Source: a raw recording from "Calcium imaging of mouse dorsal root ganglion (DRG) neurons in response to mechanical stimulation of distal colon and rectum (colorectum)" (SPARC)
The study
Colorectum, spinal nerves and attached T12 to S1 DRGs are kept alive ex vivo in 32–34°C Krebs solution. The colorectum is stimulated mechanically (distension, mucosal shear), then chemically, to characterize its sensory neurons and where they lie in the ganglia.

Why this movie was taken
It is one of many recordings, each covering a whole DRG during one stimulus. This is the T12 DRG of a male, 25.8 weeks, zymosan group. VGLUT2 sensory neurons express GCaMP6f (brighter when calcium rises); only a small share of a ganglion's neurons serve the colon. The file name suggests graded distension (15 to 60 mmHg), but this is not certain; onset times are not recorded. Widefield, 175 frames, 0 to 34.8 s, one frame in 12 kept, so brief events may be missed. Scale unknown; the record's pixel size and frame rate do not fit this file. Top: fluorescence as deposited, reduced in size. Bottom: same field, aligned, each spot's rise over baseline relative to its surroundings (black none, white 4%), lightly smoothed; it hides field-wide changes, and movement, focus shifts or debris can light it up. Rings or crescents there are probably dust.

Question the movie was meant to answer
Do any neurons in this ganglion change their calcium signal during the recording, and if so which, when and for how long?

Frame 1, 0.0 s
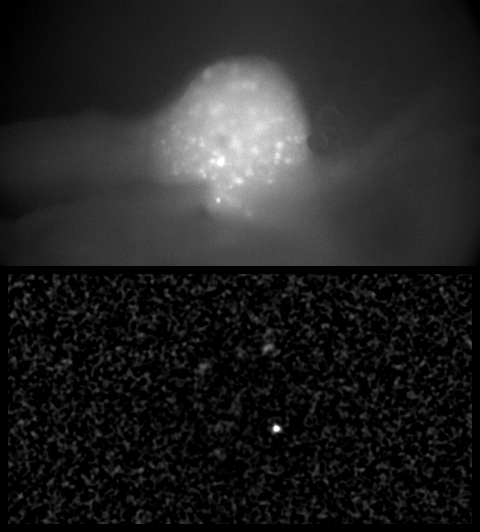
This T12 dorsal root ganglion holds the cell bodies of sensory neurons whose single axon splits, one branch running to the periphery and one to the spinal cord. A small minority innervate the colorectum. When the wall is stretched, mechanosensitive endings depolarize and fire; spikes reaching the soma open voltage-gated calcium channels, and GCaMP6f brightens as calcium binds, then fades over a fraction of a second to seconds as the cell clears it. A lasting signal therefore usually means repeated firing. The experiment asks which somata are recruited, probably by graded distension. Zymosan, from other work, inflames or sensitizes colonic afferents, but one recording cannot test that.

The ganglion bulges between dim nerve trunks, with VGLUT2 neurons resolved as bright somata mainly along its lower half and flanks; those deeper blur into a glow. Resting brightness reflects expression and depth as well as calcium, so it does not identify active cells. One compact, soma-sized spot is already above its baseline, among the bright neurons near one lateral margin of the ganglion. That neuron is probably already calcium-loaded, either firing spontaneously or answering a stimulus begun earlier. Two fainter, diffuse patches over the dome could be deeper cells or slight focus drift. Nearly all other neurons are quiet.

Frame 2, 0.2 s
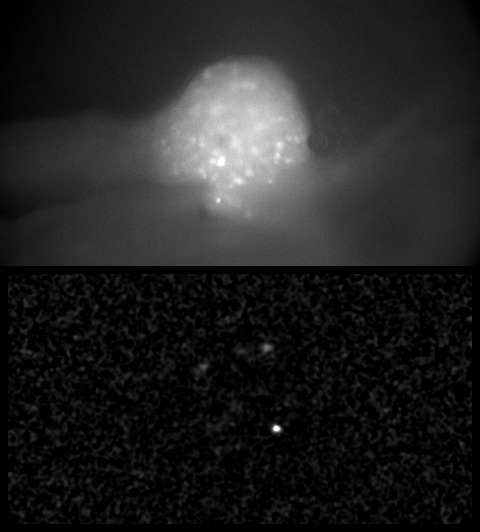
The same single neuron at the ganglion's lateral margin stays calcium-loaded, and no other neuron clearly joins it. Its fluorescence is essentially unchanged after 0.2 s, at roughly 8% over its baseline, well beyond the 4% at which the relative map saturates. The interval is too short to separate ongoing firing from the slow tail of an earlier burst, because in a DRG soma both calcium clearance and GCaMP6f's release of calcium can outlast this gap.

The two diffuse patches over the dome reappear in the same places, with a fainter hint of a third between them, so they are unlikely to be random noise. They remain broad and weak, as light from deeper, scattered somata would be, but a small focus shift could also persist this long. Whether they rise and fall independently of one another will be the better test. The remaining VGLUT2 neurons show no local calcium rise, so there is no sign yet of a wider recruitment by the stimulus.

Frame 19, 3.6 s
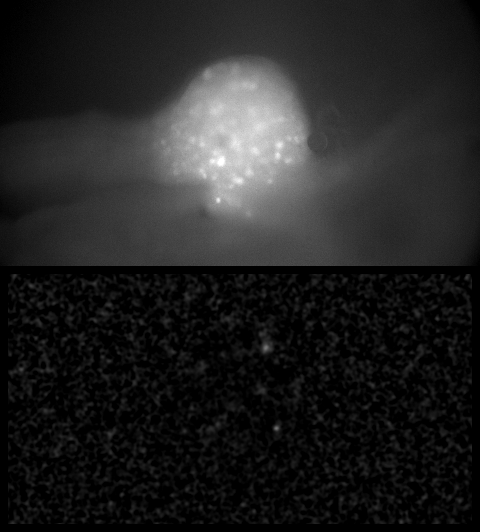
The active neuron at the lateral margin is returning toward rest. Its calcium signal falls steadily from strong at 0.2 s to less than a third of that at 3.6 s, with no visible rebound. This looks like the tail of a burst begun before the recording, with firing stopped or slowing. GCaMP6f usually releases calcium faster than this, so the seconds-long decline probably reflects the soma pumping out and sequestering calcium, perhaps with a few late spikes. Because neighbouring somata do not change with it, a focus shift is unlikely.

The dome patches now behave differently: one persists in place, while its partner and the faint hint between them weaken into the background. That fits separate deeper cells, but uneven tissue movement remains possible. No new neuron clearly joins, so this interval shows recovery rather than recruitment.

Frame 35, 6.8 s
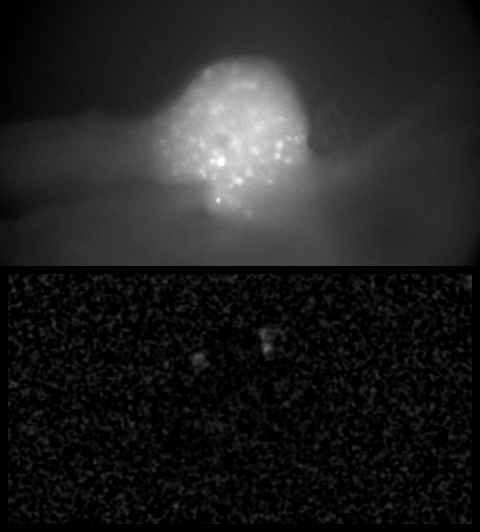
The lateral neuron completes its recovery while an opposite-flank soma may fire briefly. The lateral soma pauses in its decline near 3.8 to 4.4 s, then fades into the background by about 5.2 to 5.8 s without a rebound, so its calcium load is largely cleared; a few late spikes could explain the pause. Measured from the start of the movie, its signal lasted about 5 s, and longer if the burst began earlier. The opposite-flank soma brightens weakly at about 4.0 to 4.6 s, and a small focus inside the dome shows at 3.6 to 4.4 s. Both are under 1.2% and about a second long, as a few spikes would give.

Meanwhile a diffuse patch on the opposite shoulder of the dome emerges at about 5.2 s, reaches most of its strength by 5.8 s and then holds to 6.8 s. It lies more than a soma's width from the patch that faded early, so it is a separate source. If it is a deeper neuron, its gradual rise suggests calcium accumulating from repeated spikes, since a single spike or brief burst would raise GCaMP6f faster. The persistent dome patch stays above baseline and gains a faint neighbour at 6.8 s. Slight tissue movement or refocusing remains an alternative for these broad signals. Most other neurons remain quiet.

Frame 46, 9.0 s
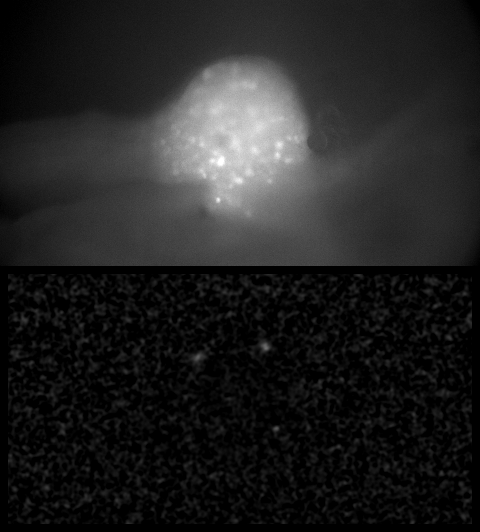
The lateral neuron that recovered earlier may be starting to load calcium again. A small, compact spot is faint at 8.0 s, almost lost by 8.6 s and clearest at 9.0 s. It coincides with the soma that began the movie active, so renewed sparse spikes in that cell are the likeliest source, although the rise is still close to the background flicker.

The persistent dome patch has lost its faint neighbour by about 7.6 s and narrows to a steadier spot. That brief partner is therefore weak evidence for a second cell. The patch on the opposite shoulder holds its place, with a fluctuating shape and no further clear growth. Two deeper neurons firing steadily would fit, as would a lasting small focus offset. Most other neurons stay quiet, so any recruitment remains sparse.

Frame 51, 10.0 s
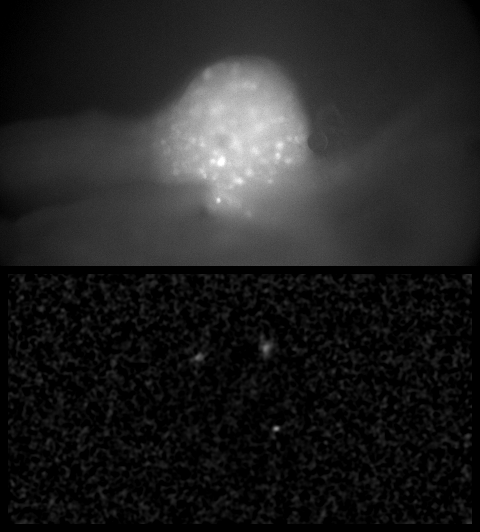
The first lateral neuron is now clearly loading calcium again, which strengthens the tentative call at 9.0 s. Its compact, soma-sized signal roughly doubles in under a second, peaks near 9.8 s at about 2% and is still high at 10.0 s. One spike would normally raise GCaMP6f and let it start falling within this time, so several spikes arriving faster than the soma can clear calcium are more likely. Its neighbours do not brighten with it, which argues against a focus shift. The signal sits on the soma that was loaded at the start, so one neuron has had two separate episodes. Whether distension or spontaneous firing drives it cannot be told without the stimulus onset.

The two diffuse patches stay in place but vary differently: the persistent dome patch becomes larger by 10.0 s, while the one on the opposite shoulder broadens at 9.2–9.6 s and then narrows. This slightly favours separate deeper cells, although uneven tissue movement could do the same. The other neurons stay quiet.

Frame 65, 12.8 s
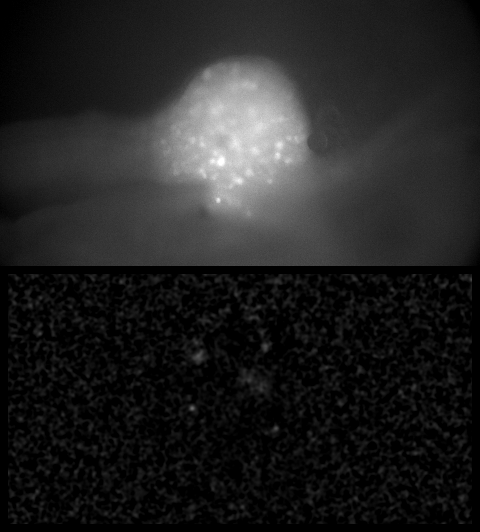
The neuron on the flank opposite the lateral cluster fires clearly, at the spot where a weaker signal showed near 4.2 s. Its compact calcium signal is little above the flicker at 11.8 s, strong by 12.4 s and already a little weaker at 12.8 s. That fast rise and early fall suit a short burst, and no neighbouring soma brightens with it, so a focus shift is unlikely.

The first lateral neuron appears to fire intermittently rather than steadily: its signal falls to less than half of its peak by 11.0 s, recovers fully by 11.8 s and fades again by 12.8 s. The dip and recovery suggest the soma clears calcium between spike groups about 2 s apart.

A broad signal also builds over the central dome from a trace at 10.4 s and persists, while the older dome patch weakens and the opposite-shoulder patch holds. Deeper neurons firing at different times would fit, but the new signal is so diffuse that uneven tissue movement remains equally plausible.

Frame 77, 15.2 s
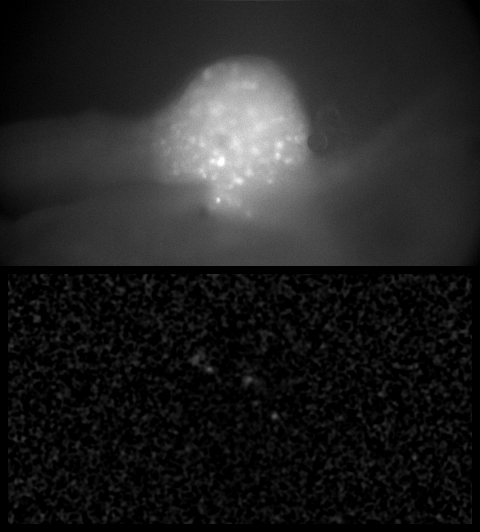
Two neighbouring neurons in the lateral cluster are active in sequence. The first soma, whose dip and recovery between 11.0 and 11.8 s came from that cell alone, fades through 13.2 s. A second, compact signal starts at about 13.4 s roughly two soma widths away, briefly overlaps the first, then stays up to 15.2 s. The rest of the field does not shift with it, so a change of active cell is likelier than movement. A signal lasting over 1.6 s suggests repeated spikes.

The opposite-flank neuron is almost back to rest by 13.2 s and gone by 13.6 s, confirming a short burst. A new soma-sized signal emerges within the dome beside the opposite-shoulder patch, from a trace at 14.2–14.4 s to clear by 14.8–15.2 s, probably another neuron starting to fire.

The older dome patch stretches beside a darkened area at 13.2 s and fades by 14.4 s, a pairing that favours tissue movement there. The central dome signal contracts to a smaller focus by 15.2 s, more cell-like but still uncertain.

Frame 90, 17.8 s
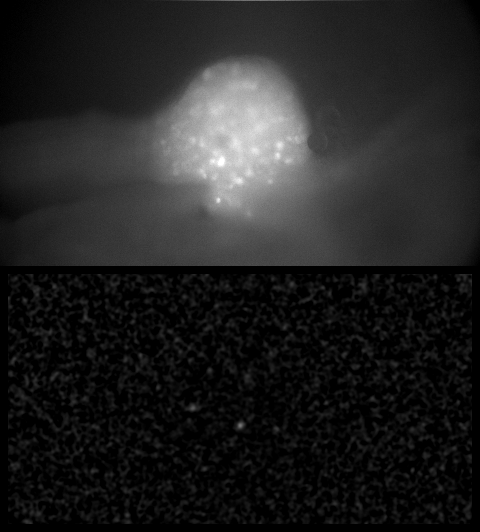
The ganglion's activity passes to a different neuron: as others clear their calcium, one in the lower middle of the ganglion loads up. That cell's compact signal is a trace at 16.0 s, clear by 16.4 s and strongest at 17.4–17.8 s. A climb lasting over a second suggests repeated spikes adding calcium faster than the soma removes it. In the lateral cluster the second neuron is nearly at rest by 15.8 s, and the first, at the place where it was loaded at the start, rises again by 16.4 s, peaks near 17.0 s and fades, a shorter and weaker burst. The opposite-flank neuron also returns, brightening by 17.6–17.8 s at the spot where it fired at 12.4 s.

The compact dome neuron beside the opposite-shoulder patch declines from 15.4 s to about half by 16.4 s, leaving a weak residue, as at the end of a short spike train. The shoulder patch fades a little later. The neuron rose while the patch was level and is much more compact, so they are probably separate sources, though shared tissue movement is not excluded. The central dome signal weakens and spreads again, so it looks less cell-like. These staggered timings fit sparse individual firing better than simultaneous recruitment.

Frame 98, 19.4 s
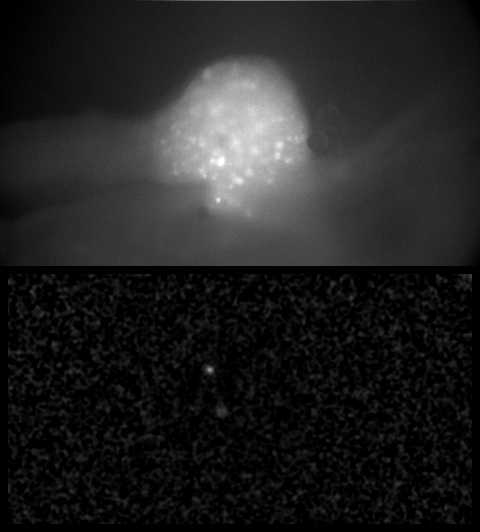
The dome neuron that responded from 14.4 s now fires again and more strongly, while the lower-middle soma clears its calcium. Its compact signal is a weak residue until 18.0 s, clear by 18.4 s, climbs to a maximum near 19.2 s, about twice its earlier peak, and is still high at 19.4 s. A rise spread over about a second again suggests repeated spikes. Two responses at one sharp, stationary spot make this a convincing cell, unlike the diffuse dome patches.

The lower-middle neuron fades steadily from 17.8 s and is gone by 19.2 s, about 3 s after its onset. The opposite-flank soma dims slightly by 18.2–18.4 s, brightens again at 18.6–18.8 s and is gone by 19.4 s, probably two brief spike groups under a second apart.

A broader, weaker signal appears at 18.8 s in the central lower ganglion and persists, probably a deeper or out-of-focus neuron. These separate time courses argue against whole-tissue movement.

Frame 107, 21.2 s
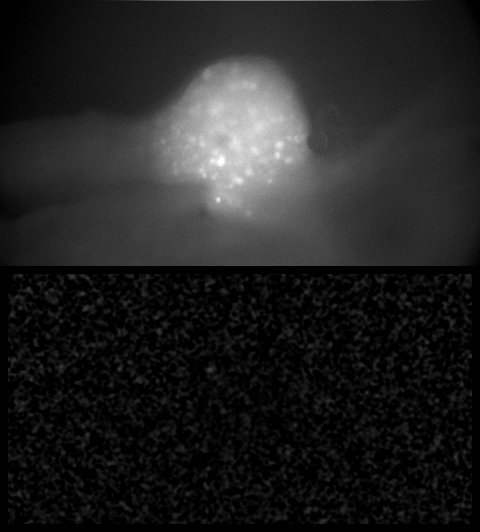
The dome neuron has stopped or nearly stopped firing and is clearing its calcium, and no other neuron takes over strongly, so this is a lull after the run of staggered activity. Its compact signal declines smoothly from 19.2 s, halves by about 20.4 s and is only a trace by 21.0 s, as expected if a short spike train ends and pumps and buffers then restore resting calcium. From onset near 18.2 s the response lasts about 3 s, similar to the lower-middle neuron. A slight upturn at 21.2 s could be the first sign of renewed firing.

The weak signal in the central lower ganglion fades to the background by 20.2–20.4 s, returns at 20.8 s in the same place and weakens again by 21.2 s. Both episodes have the same soma-sized outline, so brief spikes in a slightly deeper cell are a reasonable reading. It lies at the edge of a dim round area, however, where slight tissue movement could produce a similar flicker, and its neuronal origin remains uncertain.

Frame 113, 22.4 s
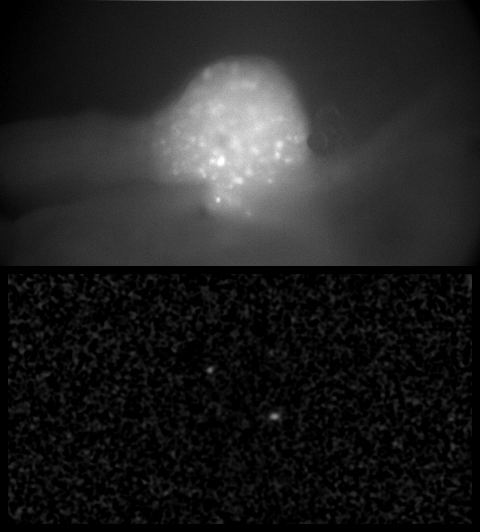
The lull ends as two neurons load calcium in turn. The dome soma goes first: its compact signal is a trace at 21.2 s, clear by 21.4 s, highest around 21.6–21.8 s and only slowly declining by 22.4 s. It is at the same position as the dome neuron that had just recovered, now firing a third time and slightly more weakly.

The second soma, in the lateral cluster, appears at 21.6–21.8 s and climbs through 22.4 s. It is the neighbour that was active from about 13.4 to 15.6 s, now already stronger than in that first response. The continuing rise suggests repeated spikes outpacing calcium clearance. It strengthens while the dome cell fades, which argues against shared movement and suggests each neuron fires on its own schedule, whether driven by distension or spontaneously.

Faint patches on the shoulder and in the central lower ganglion come and go without becoming convincing. Most other neurons remain quiet.

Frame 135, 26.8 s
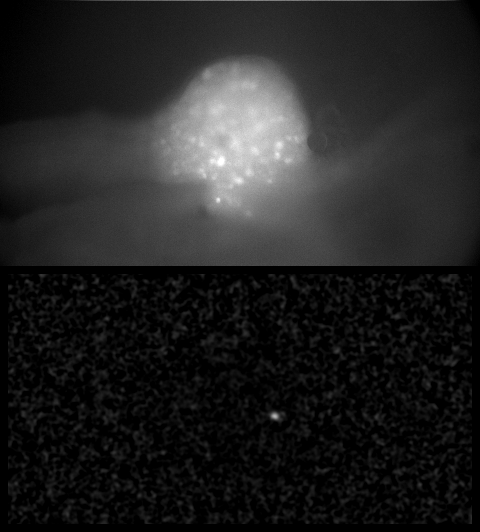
A single neuron in the lateral cluster now carries nearly all the detectable local activity, and it keeps firing instead of recovering. Its compact signal is still clear at 23.2 s, dips to about half by 24.0 s, is strong again by 24.6 s, then stays high from 25.0 to 26.8 s. Calcium has therefore been raised for about 5 s since 21.8 s, longer than the roughly 3 s responses of the dome and lower-middle neurons. The dip and rebound suggest that firing paused long enough for partial clearance before spikes resumed, after which calcium entry roughly matched removal. Maintained distension could drive this in a slowly adapting afferent, but spontaneous firing would look the same without the stimulus timing.

The dome neuron's third response ends. It weakens at 23.2 s, is a trace at 23.8 s and is nearly gone by 24.6 s, about 3 s after onset. A faint signal at 23.8 s returns to the central lower spot seen at 19.4 and 20.8 s and does not last. The opposite-flank soma shows a weak rise of under a second at about 26.4–26.8 s, perhaps a spike or two. No other neuron clearly joins.

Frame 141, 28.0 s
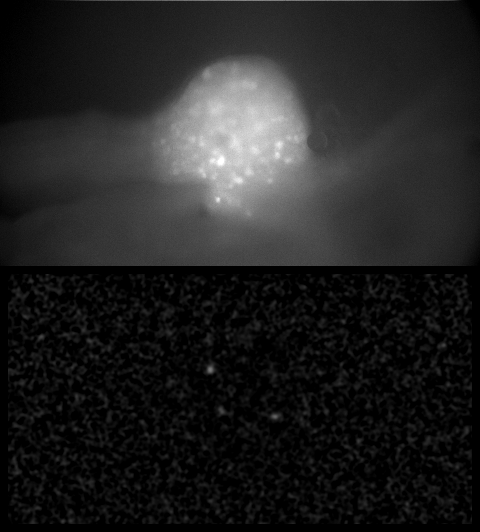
A soma within the dome begins loading calcium again as the long-active lateral-cluster neuron starts to wind down. The dome signal is a trace at 27.4 s, clear by 27.6 to 27.8 s and strongest at 28.0 s. This climb over about 0.6 s suggests several spikes adding calcium faster than it is cleared. It sits at the position of the dome neuron that responded from about 14.4, 18.2 and 21.2 s, so this is probably a fourth bout in one cell.

The lateral neuron weakens by 28.0 s but stays above rest, so its elevation has lasted over 6 s. Its firing has probably slowed, letting removal exceed entry.

A fainter signal in the central lower ganglion emerges at about 27.4 s and strengthens alongside the dome cell. It returns to the spot beside the dim round area that flickered at 19.4, 20.8 and 23.8 s. Its rise with the dome cell could reflect a shared drive to two neurons, but equally a small tissue movement, so it remains uncertain.

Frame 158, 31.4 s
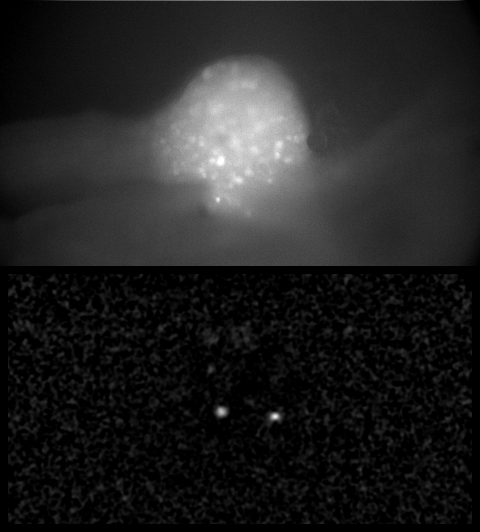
Two neurons are now loading calcium strongly, the lateral-cluster cell and the one in the central lower ganglion, while the dome neuron recovers. The lateral cell first finishes clearing: it is barely detectable at 28.6 s and near background by 29.2–29.4 s, ending an elevation of about 7 s. It then reappears at the same place by 30.0–30.2 s and climbs to well over 3% by 31.4 s, so spikes have probably resumed faster than calcium can be removed.

The central lower signal is modest at 28.6–29.2 s, falls by half at 29.6 s, then jumps by 30.2 s and stays high as a compact, round soma. A slight tissue movement is now an unlikely explanation: it is probably a neuron with low resting fluorescence, at the edge of the dim round area. Both cells rise within about 0.6 s of each other, which could reflect a common drive such as distension, or coincidence.

The dome neuron weakens from 30.8 s to a trace at 31.4 s, a bout of about 4 s. The diffuse dome haze remains unconvincing.

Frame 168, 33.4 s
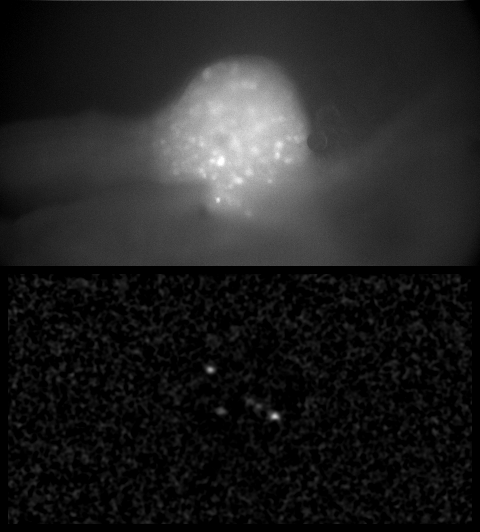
The lateral-cluster neuron keeps firing while the central lower neuron recovers and the dome neuron restarts. The lateral soma stays strongly calcium-loaded from 31.4 to 33.4 s, peaking near 32.0 s and easing only slightly, so the present bout has lasted over 3 s with calcium entry probably still close to removal. The central lower soma holds until about 32.0 s, then declines to a weak signal by 33.4 s, as expected if its spikes slow or stop and calcium is cleared. Its divergence from the lateral cell weakens the case for a common drive, though two afferents could adapt at different rates to one stretch.

The dome neuron never quite returned to rest: its trace strengthens from 32.4 to 32.8 s and jumps by 33.4 s, suggesting sparse spikes, then a faster burst, probably its fifth bout. Its rise against the central cell's fall argues against movement.

Between the central and lateral cells, two faint foci emerge from about 32.2 s. The stronger rises briefly at 32.4–32.6 s, falls back by 33.0 s and returns by 33.4 s, while the other stays weak. Such a brief rise and fall suits a neuron beginning to fire, but movement is not excluded.

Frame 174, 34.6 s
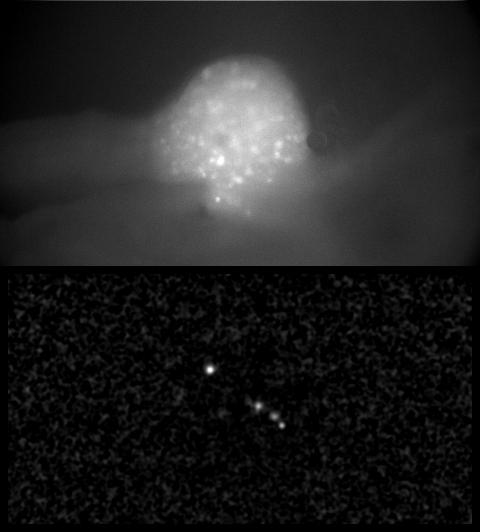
Activity spreads to more neurons as the recording nears its end: four somata are calcium-loaded together, more than at any earlier point I could call convincingly. The dome neuron climbs from 33.4 s to near its brightest by about 34.2 s and holds there, so its spikes are probably still arriving as fast as calcium is removed. Of the two weak foci between the central and lateral cells, one strengthens into a compact soma by 34.2 s and dims slightly by 34.6 s, making it a probable neuron; the other stays faint.

The long-active lateral-cluster neuron declines to a moderate signal, while another lateral soma appears at 33.8–34.0 s and is still climbing at 34.6 s. Both remain separately visible, so this is a different cell rather than movement of the first. It also lies about a soma's width from the lateral neuron that was active at the start, so it is probably a third member of the cluster. The central lower neuron finishes clearing by 34.6 s.

Stronger distension could recruit more afferents like this, but chance overlap remains possible without stimulus timing. These latest responses are still in progress, so their durations are not yet known.

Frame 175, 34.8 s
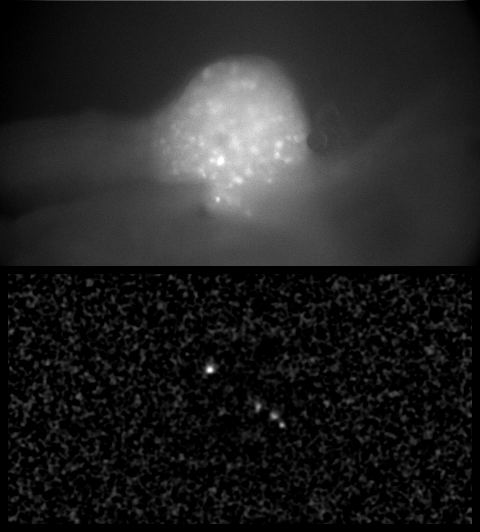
The same four somata are still calcium-loaded when the recording ends, and none has returned to rest. The dome neuron stays strong. The two lateral-cluster neighbours hold moderate signals, while the soma between the central and lateral cells dims a little further, perhaps because its spiking is slowing. That dimming is tentative, because flicker rises across the whole field in this last frame and blurs the outlines of the signals. No new neuron joins.

Over 35 s, about eight somata, a small minority of the ganglion's VGLUT2 neurons, showed convincing local calcium rises. These lasted from about a second to about 7 s, and the dome neuron, two lateral-cluster neurons and the opposite-flank neuron were active repeatedly, each at a fixed position. Staggered onsets and separate recoveries fit individual spike trains better than tissue movement. Sparse recruitment is what a few colorectal afferents would give, but without stimulus times this movie cannot separate distension responses from spontaneous firing, nor show an effect of zymosan.

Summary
DRG sensory neurons signal by spiking. Spikes reaching the soma admit calcium, which brightens GCaMP6f until pumps and buffers restore rest. Over 35 s most VGLUT2 neurons in this ganglion showed no local rise, while about eight fired in staggered bouts. The first lateral neuron began the movie calcium-loaded (about 8% over baseline), recovered by about 5.8 s and fired again, more weakly, with peaks near 9.8, 11.8 and 17.0 s. An opposite-flank neuron fired briefly at 12.4 and 17.6–18.8 s, and perhaps weakly at 4.2 and 26.5 s. A lower-middle neuron responded once (16–19.2 s). A dome neuron fired in about five bouts, starting near 14.4, 18.2, 21.2, 27.4 and 32.4 s. A second lateral neuron was active from 13.4 to 15.6 s, from 21.8 to about 29 s, and from 30 s to the end. A central lower neuron flickered weakly from 18.8 s and was strongly active from 30.2 to about 33.4 s. Two further somata, one between the central and lateral cells and a third lateral cell, joined after 33 s, giving four active together at the end.

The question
Partly answered. Yes, individual neurons change their calcium signal, for about 1 to 7 s, and their timings differ. The clearest evidence is the first lateral neuron (0.0–5.8 s), the dome neuron, the second lateral neuron (21.8–29 s and from 30 s), the central lower neuron (30.2–33.4 s) and the four somata at 34.2–34.8 s. The diffuse dome patches are left undecided. The main one stays in place at 1.5–2% from 0 s until it fades at 12–14.5 s, and the opposite-shoulder one lasts from about 5.2 to 17 s. Deep neurons could do this, but both are slow, and the main patch fades beside a darkening area, as uneven movement would. Start and end responses are truncated, brief events may be missed, and field-wide changes are hidden. No neuron shows an obvious four-step response of the kind graded distension might give (5 s steps in a closely related preparation, PMC6513768). In another recording labelled as the same stimulus in the same focal plane, the dome, central lower, first lateral and third lateral positions stayed quiet while other cells were active. Nothing here therefore links these responses to distension, the colon or zymosan, and spontaneous firing remains fully possible.

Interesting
1. The dome neuron's bouts start about 3 to 6 s apart. This could reflect stepped distension, residual gut contractions or intrinsic bursting. The repetition is fairly certain, its regularity is not. The bath of a closely related preparation already contains nifedipine (PMC6513768), which would make gut contractions less likely if the same was used here. Recording colonic pressure simultaneously, imaging without any stimulus, or cutting the peripheral nerve would test these.

2. Neighbouring lateral somata are active in succession (13.2–13.6 s) and together (34.0–34.8 s). They could serve the same target or be coupled through satellite glia, whose gap-junction coupling increases after colonic inflammation in mice (PMC4602093). Confidence is low, because two overlaps are few and chance could produce them. Compare pair timing with chance, test gap-junction blockers, and trace colonic neurons retrogradely.

3. Most of the active somata do not coincide with the brightest resting neurons. The clearest case is the central lower neuron, at the edge of a dim round area, where weaker signals at 19.4, 20.8 and 23.8 s occupy the same place. Choosing bright cells would miss such neurons. Confidence is moderate, since widefield glow blurs resting outlines. Confocal imaging and a high-potassium challenge would check it.

